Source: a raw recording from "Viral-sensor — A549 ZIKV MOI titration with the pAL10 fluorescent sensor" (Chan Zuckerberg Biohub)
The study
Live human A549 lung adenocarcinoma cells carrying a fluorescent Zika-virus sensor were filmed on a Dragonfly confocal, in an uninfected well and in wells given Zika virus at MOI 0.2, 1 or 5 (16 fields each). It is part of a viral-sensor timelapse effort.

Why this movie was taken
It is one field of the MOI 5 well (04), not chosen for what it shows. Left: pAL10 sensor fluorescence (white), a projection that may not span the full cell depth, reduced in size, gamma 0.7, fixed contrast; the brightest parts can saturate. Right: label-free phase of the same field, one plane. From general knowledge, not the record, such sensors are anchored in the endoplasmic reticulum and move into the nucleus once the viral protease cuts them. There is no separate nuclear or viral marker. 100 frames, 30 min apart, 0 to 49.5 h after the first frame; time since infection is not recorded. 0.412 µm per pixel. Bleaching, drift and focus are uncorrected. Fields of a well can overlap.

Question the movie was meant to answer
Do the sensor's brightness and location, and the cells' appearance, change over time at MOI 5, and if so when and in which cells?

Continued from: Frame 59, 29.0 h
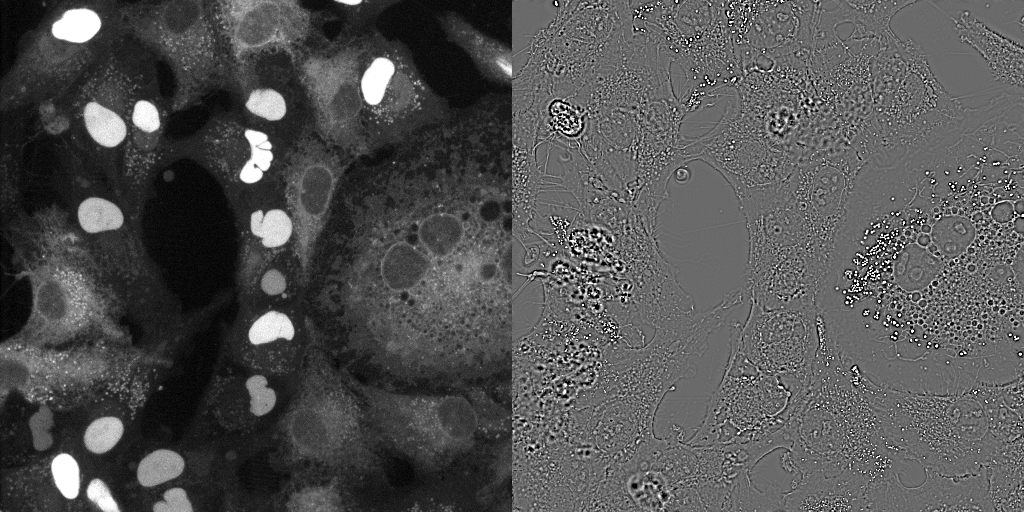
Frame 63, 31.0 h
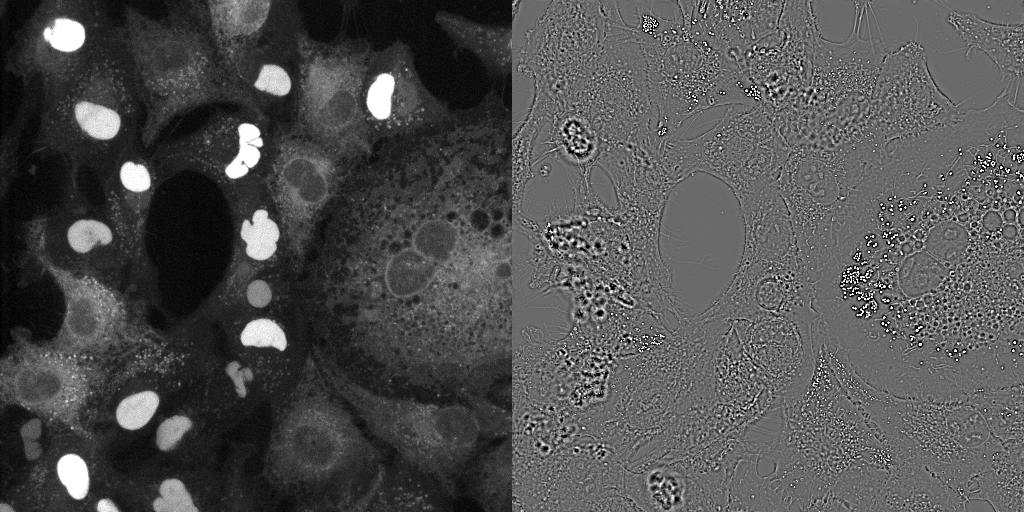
The virus-positive cells are mostly reshaping their nuclei rather than newly cutting sensor, and no clear new death appears. In the left-hand group, an oval filled nucleus acquires a notch by 30.0 h and is kidney-shaped by 31.0 h. The lower daughter of the first positive division also gains lobes. Neither nucleus has divided in the meantime, which strengthens the case for force from the cytoplasm, probably from expanding replication compartments. Below, the kidney-shaped nucleus becomes a narrow, branched body by 31.0 h, without blebbing; this could be severe deformation or early death.

A small, very bright nucleus travels down beside the gap with its faint, punctum-ringed juxtanuclear zone ahead of it, so the two move as a unit. The cells seal the lower part of the gap by about 30.5 h, while the upper opening lengthens into a crescent. The weak daughter nucleus stays dim; its satellite is still present at 30.0 h and then fades or leaves the plane by 30.5 h. The granular left-hand cells and the multinucleate cell remain rimmed and uncut.

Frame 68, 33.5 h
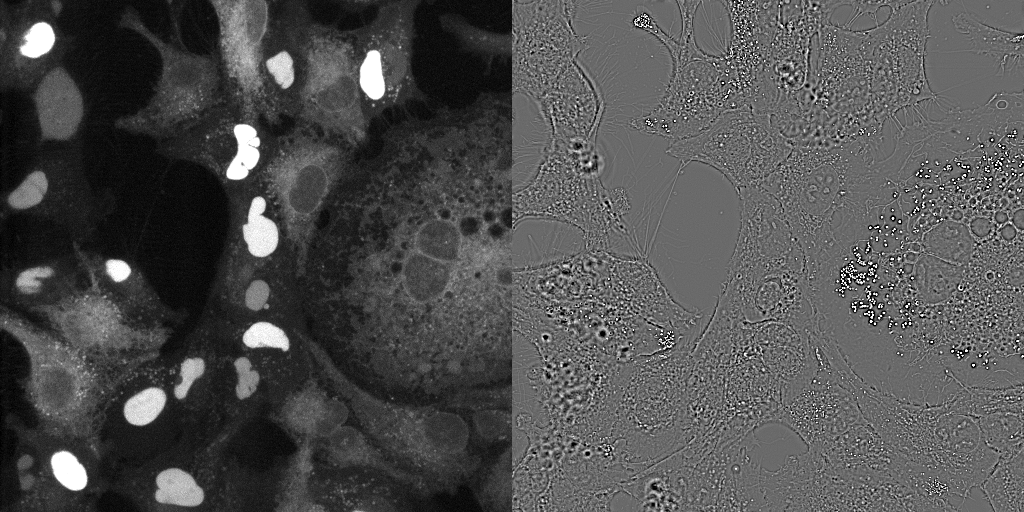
A positive cell is probably entering mitosis at the upper left, while an uncut cell completes division. The positive cell's filled nucleus dims by 33.0 h as its cytoplasm brightens; by 33.5 h it is a smooth, evenly filled oval without blebs, matching the earlier mitotic entries, though leakage from a failing nucleus is possible. Near the lower right, a rimmed, uncut cell contracts by 31.5 h and is two bodies by 32.0 h, which respread without obvious nuclear filling.

The small, very bright nucleus travels down into the left-hand group as its cell's upper process thins and withdraws by 33.5 h, so the upper gap reopens widely. That nucleus is then smaller, perhaps compressed or condensing. The notched nucleus beside it becomes deeply divided into fingers, either worsening deformation or early death. The branched nucleus below persists and regains area with little change in brightness, favouring deformation over the early death suggested at 31.0 h. A tiny satellite is visible again beside the weak daughter nucleus, supporting a micronucleus. The multinucleate cell stays uncut.

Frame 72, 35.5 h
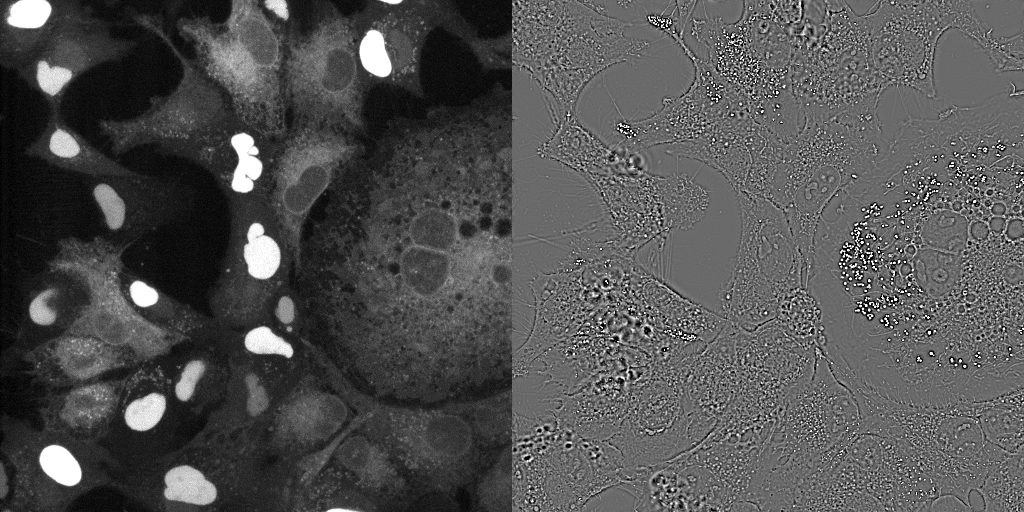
A reporter-positive cell's nucleus probably ruptures and reseals, while a third positive division completes. The lobed nucleus beside the gap, probably the lower daughter of the first positive division, abruptly dims at 34.5 h as cut fragment floods its cytoplasm. The cell stays spread and its nuclear outline persists, unlike mitosis. The nucleus is bright again by 35.0 h and the cytoplasm clears further by 35.5 h, fitting envelope repair and reimport. Mechanical strain from the deforming cytoplasm is a plausible cause.

The smooth upper-left cell becomes two bodies by 34.5 h, and both daughters refill their nuclei by 35.5 h while still joined by a thin bridge. This confirms mitosis rather than leakage. In the left-hand group, an uncut cell rounds up with a sensor-poor centre at 35.0 h and is two uncut daughters by 35.5 h.

The fingered nucleus becomes a crescent around a dark juxtanuclear zone, and the small bright nucleus persists without shrinking further; both now argue against early death. The multinucleate cell stays uncut.

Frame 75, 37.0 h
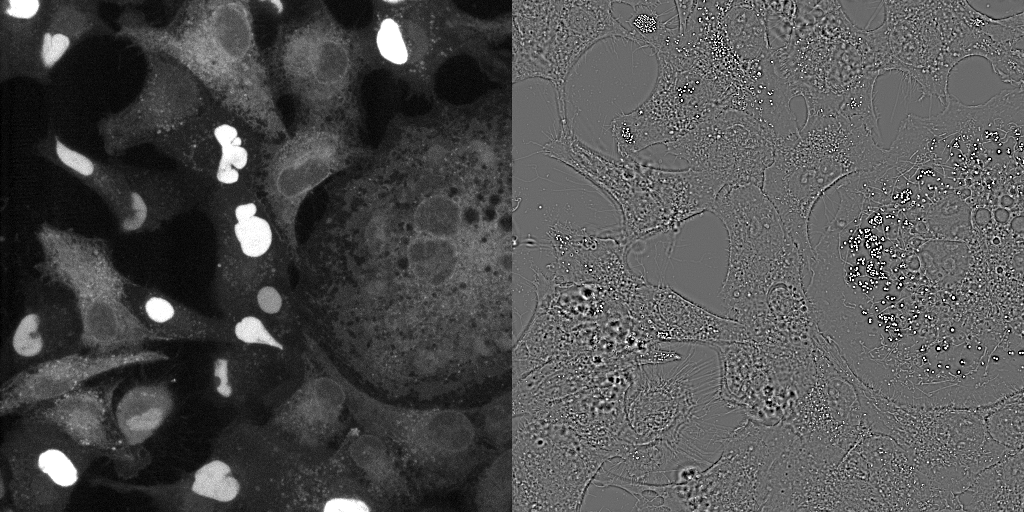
At least one reporter-positive cell is failing, while others' nuclei are pulled out of shape. Near the lower part of the gap, the dim nucleus that was branched at 31.0 h loses brightness by 35.5 h, is only a trace at 36.0 h and gone by 36.5 h, as coarse refractile bodies gather there. No daughters appear, so this is probably another death, coming about five hours after the severe deformation; the two could be linked, though the nucleus had regained area in between. The narrow nucleus beside it thins and notches by 37.0 h, and its cell's edges retract, which could be strain or early death.

In the lower-left group, an oval nucleus still bright at 36.5 h spills cut fragment into its contracting cell by 37.0 h, leaving an irregular brighter core. Mitotic entry is possible, but the core and faint blebs beside it also fit nuclear rupture or death.

One upper-left daughter's nucleus stretches to a point along its tensed cell, while the dim nucleus beneath folds abruptly into a crescent, probably around a juxtanuclear compartment. The weak daughter nucleus rounds up but stays dim, so envelope import has not recovered. The granular left-hand cells and the multinucleate cell remain uncut.

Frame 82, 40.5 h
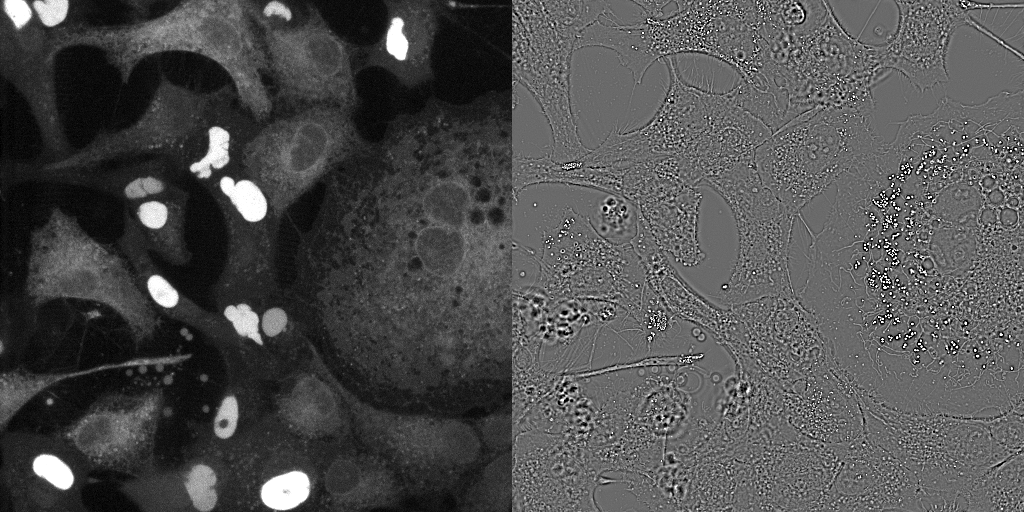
A reporter-positive cell that rounds up in the lower-left group fails without dividing, while a nearby nucleus ruptures and recovers. The cell that spilled cut fragment at 37.0 h is an evenly filled ball by 37.5 h, then loses most of its sensor by 39.0 h, leaving retraction fibres. Its body stays granular in phase, and sensor-filled vesicles lie nearby by 40.5 h. No daughters appear, so this is probably another death, perhaps from stalled mitosis.

Beside the gap, a bright-nucleus cell floods its still-spread cytoplasm at 38.0 h and has a bright nucleus of nearly its former size again by 38.5 h, while the cytoplasm clears further by 39.0 h. It is the same nucleus that flooded at 34.5 h, suggesting that a strained envelope can fail and reseal repeatedly. In other cells, compressive cytoskeletal force causes such ruptures in interphase and membrane-repair machinery closes them (PMC8657813).

Other deformations relax: the pointed upper-left daughter nucleus rounds up, its folded neighbour opens, and the narrow notched nucleus widens around a dark hole. These weaken the case for early death. The weak daughter nucleus stays dim, and the multinucleate cell uncut.

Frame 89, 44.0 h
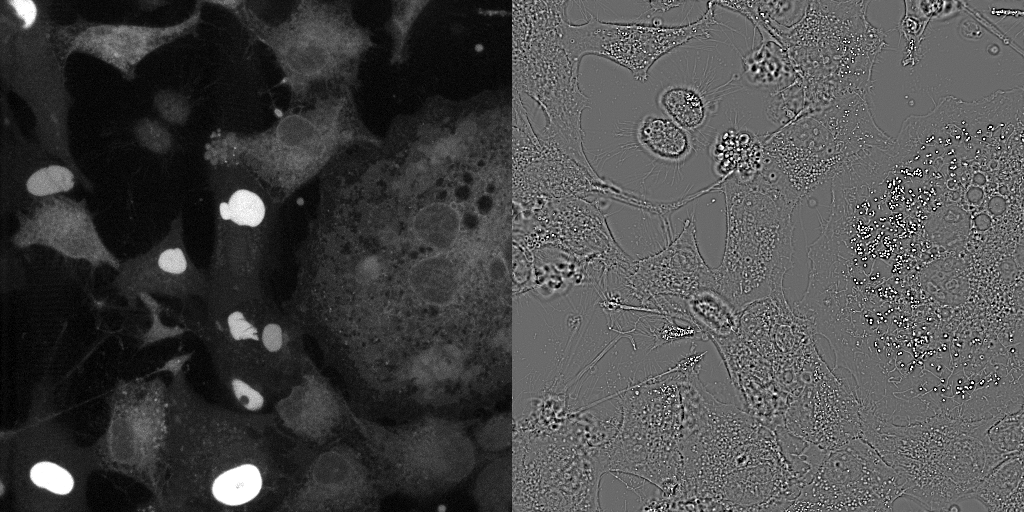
Death among reporter-positive cells speeds up, with at least four failing between 41.0 and 43.0 h. At the upper right, one cell's filled nucleus is gone by 41.0 h, and sensor-bearing fragments lie near the edge by 42.0 h. Beside the upper island, the finger-lobed nucleus spills cut fragment into its cytoplasm at 42.0 h, breaks apart by 43.0 h and leaves refractile blebs. The narrow, bright nucleus below also spills at 42.0 h, around a brighter core, and has lost its signal by 42.5 h as a compact, refractile body remains. At the bottom edge, a lobed nucleus spills into its contracting cell at 42.5 h, and only dim fragments and large blebs remain at 43.0 h. Unlike the earlier rupture that recovered, these spills lead to collapse, suggesting apoptosis with membrane failure, probably from accumulated viral damage.

Uncut cells remain active: a dim cell above the gap contracts around a sensor-poor centre at 43.5 h and is two round daughters on retraction fibres by 44.0 h. A left-hand uncut cell stretches a tail that snaps, leaving a sensor-containing piece behind. The multinucleate cell stays uncut.

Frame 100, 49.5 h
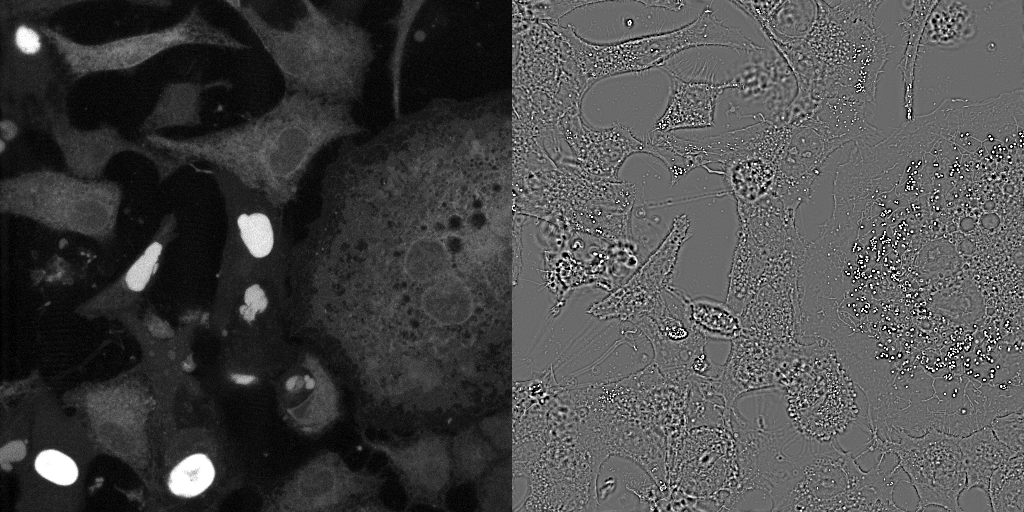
By the end of filming, reporter-positive cells are still dying while cells with uncut sensor keep dividing and spreading, so uncut cells make up more of this field. At the left margin, a positive cell loses its small narrow nucleus by 47.5 h as its body swells into a smooth balloon, then breaks into sensor-bearing fragments by 48.5 h. That swelling suggests membrane failure. Near the multinucleate cell, the weak daughter of the second positive division also dies: its oval nucleus, dim throughout the day since it formed, is intact at 48.5 h, angular at 49.0 h and replaced by bright fragments in a rounded, blebbed mass at 49.5 h, fitting apoptosis. Its uncut neighbour curls around the remains, so that cell may be overlapping, engulfing them or failing too.

Surviving positive nuclei remain strained: the weak daughter's lobed sister nucleus appears as two pieces at 45.0 h and as one rounded body by 47.5 h, another elongates with its migrating cell, and the nucleus with a dark hole narrows to a sliver, perhaps condensing.

The uncut daughters above the gap flatten by 45.0 h without nuclear filling. At lower right, another uncut cell contracts around a sensor-poor centre at 48.5 h and is two bodies by 49.0 h. The multinucleate cell never visibly cuts its sensor; whether it and other uncut cells escaped infection or restrict replication cannot be told without a viral marker.

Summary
A549 cells carry pAL10 on ER membranes. Zika protease, made on the same membranes, probably cuts it and frees a fluorescent fragment that enters the nucleus. From 0 to about 10 h the cells migrate and divide with uncut sensor: an ER mesh, rimmed envelopes and dimmer nuclei; one cell dies at 8.5 h, before clear sensor release. From 10.5 to 12 h several nuclei fill over one to two hours; by 15 h most have, and stragglers follow to about 18 h and beyond. Cut fragment then accumulates as ER signal fades. Positive cells still crawl, and at least three clearly complete division (by 23.5, 26 and 34.5 h), probably others from 14 h, with the fragment mixing into the cytoplasm at mitosis and usually returning to daughter nuclei. Many nuclei become lobed around a juxtanuclear zone, probably a replication compartment. About fourteen positive cells probably die, from 15.5 h onward, with four at 41–43 h. Uncut cells keep dividing, so by 49.5 h they make up more of the field, including a large multinucleate cell.

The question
The movie answers this largely for location. Strongly filled nuclei number 1 to 2 up to 12 h, about 9 at 15 h, 19 at 18 h and 25 at 21 h, then fall to about 8 by 49.5 h. The same count stays at 0 to 6 in two uninfected fields and at 8 or fewer in an MOI 0.2 field, but peaks at 25 to 30 in two other MOI 5 fields, so filling goes with virus dose. Those fields are few and not all independent. Onset is about 10.5–12 h after the first frame, in scattered cells, then in most, but never in the multinucleate cell and several others. Brightness is less secure: average sensor signal over cells falls by roughly a quarter to a half even without virus, while positive nuclei brighten to saturation. Appearance also changes, with nuclear deformation, blebbing and loss of positive cells; an uninfected field instead fills almost completely. Without a viral marker or known infection time, the movie cannot prove that Zika caused each change, or that uncut cells are uninfected.

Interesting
1. The lipid-rich multinucleate cell never releases sensor while its neighbours do, and other uncut cells keep dividing. In a similar A549 reporter line, cells without nuclear signal rarely died (PMC5850402). They may have escaped infection, restrict replication through interferon, which strongly limits Zika in A549 cells (PMC7290589), or, in the giant cell, dilute the protease. The persistence is certain, the cause unknown. Stain for viral RNA, NS3 and interferon-induced proteins, and repeat with JAK inhibition.

2. Positive nuclei bend around a juxtanuclear zone, as beside Zika's ER-derived compartment in other cells (PMC8699624), and one apparently ruptures at 34.5 h, reseals by 35 h, and repeats this at 38–38.5 h. Replication compartments may strain the envelope until repair fails, since later spills at 42–42.5 h end in death. I am fairly confident of deformation, moderately of rupture. Image lamin, cGAS or BAF, an independent nuclear reporter and double-stranded RNA, and perturb the cytoskeleton.

3. Two divisions of positive cells look faulty. One leaves three unequal nuclei at 17.5 h, whose cells die or vanish by 28.5 h. Another leaves a daughter with a small, dim nucleus and satellite body from 27 h, which stays dim and breaks up at 49.5 h. Infection may disturb segregation or envelope reassembly, as in neural progenitors (PMC5180086), but A549 cells are cancer cells and may do this anyway. Confidence is low, from two cases. Score micronuclei with labelled histone in infected and uninfected wells.

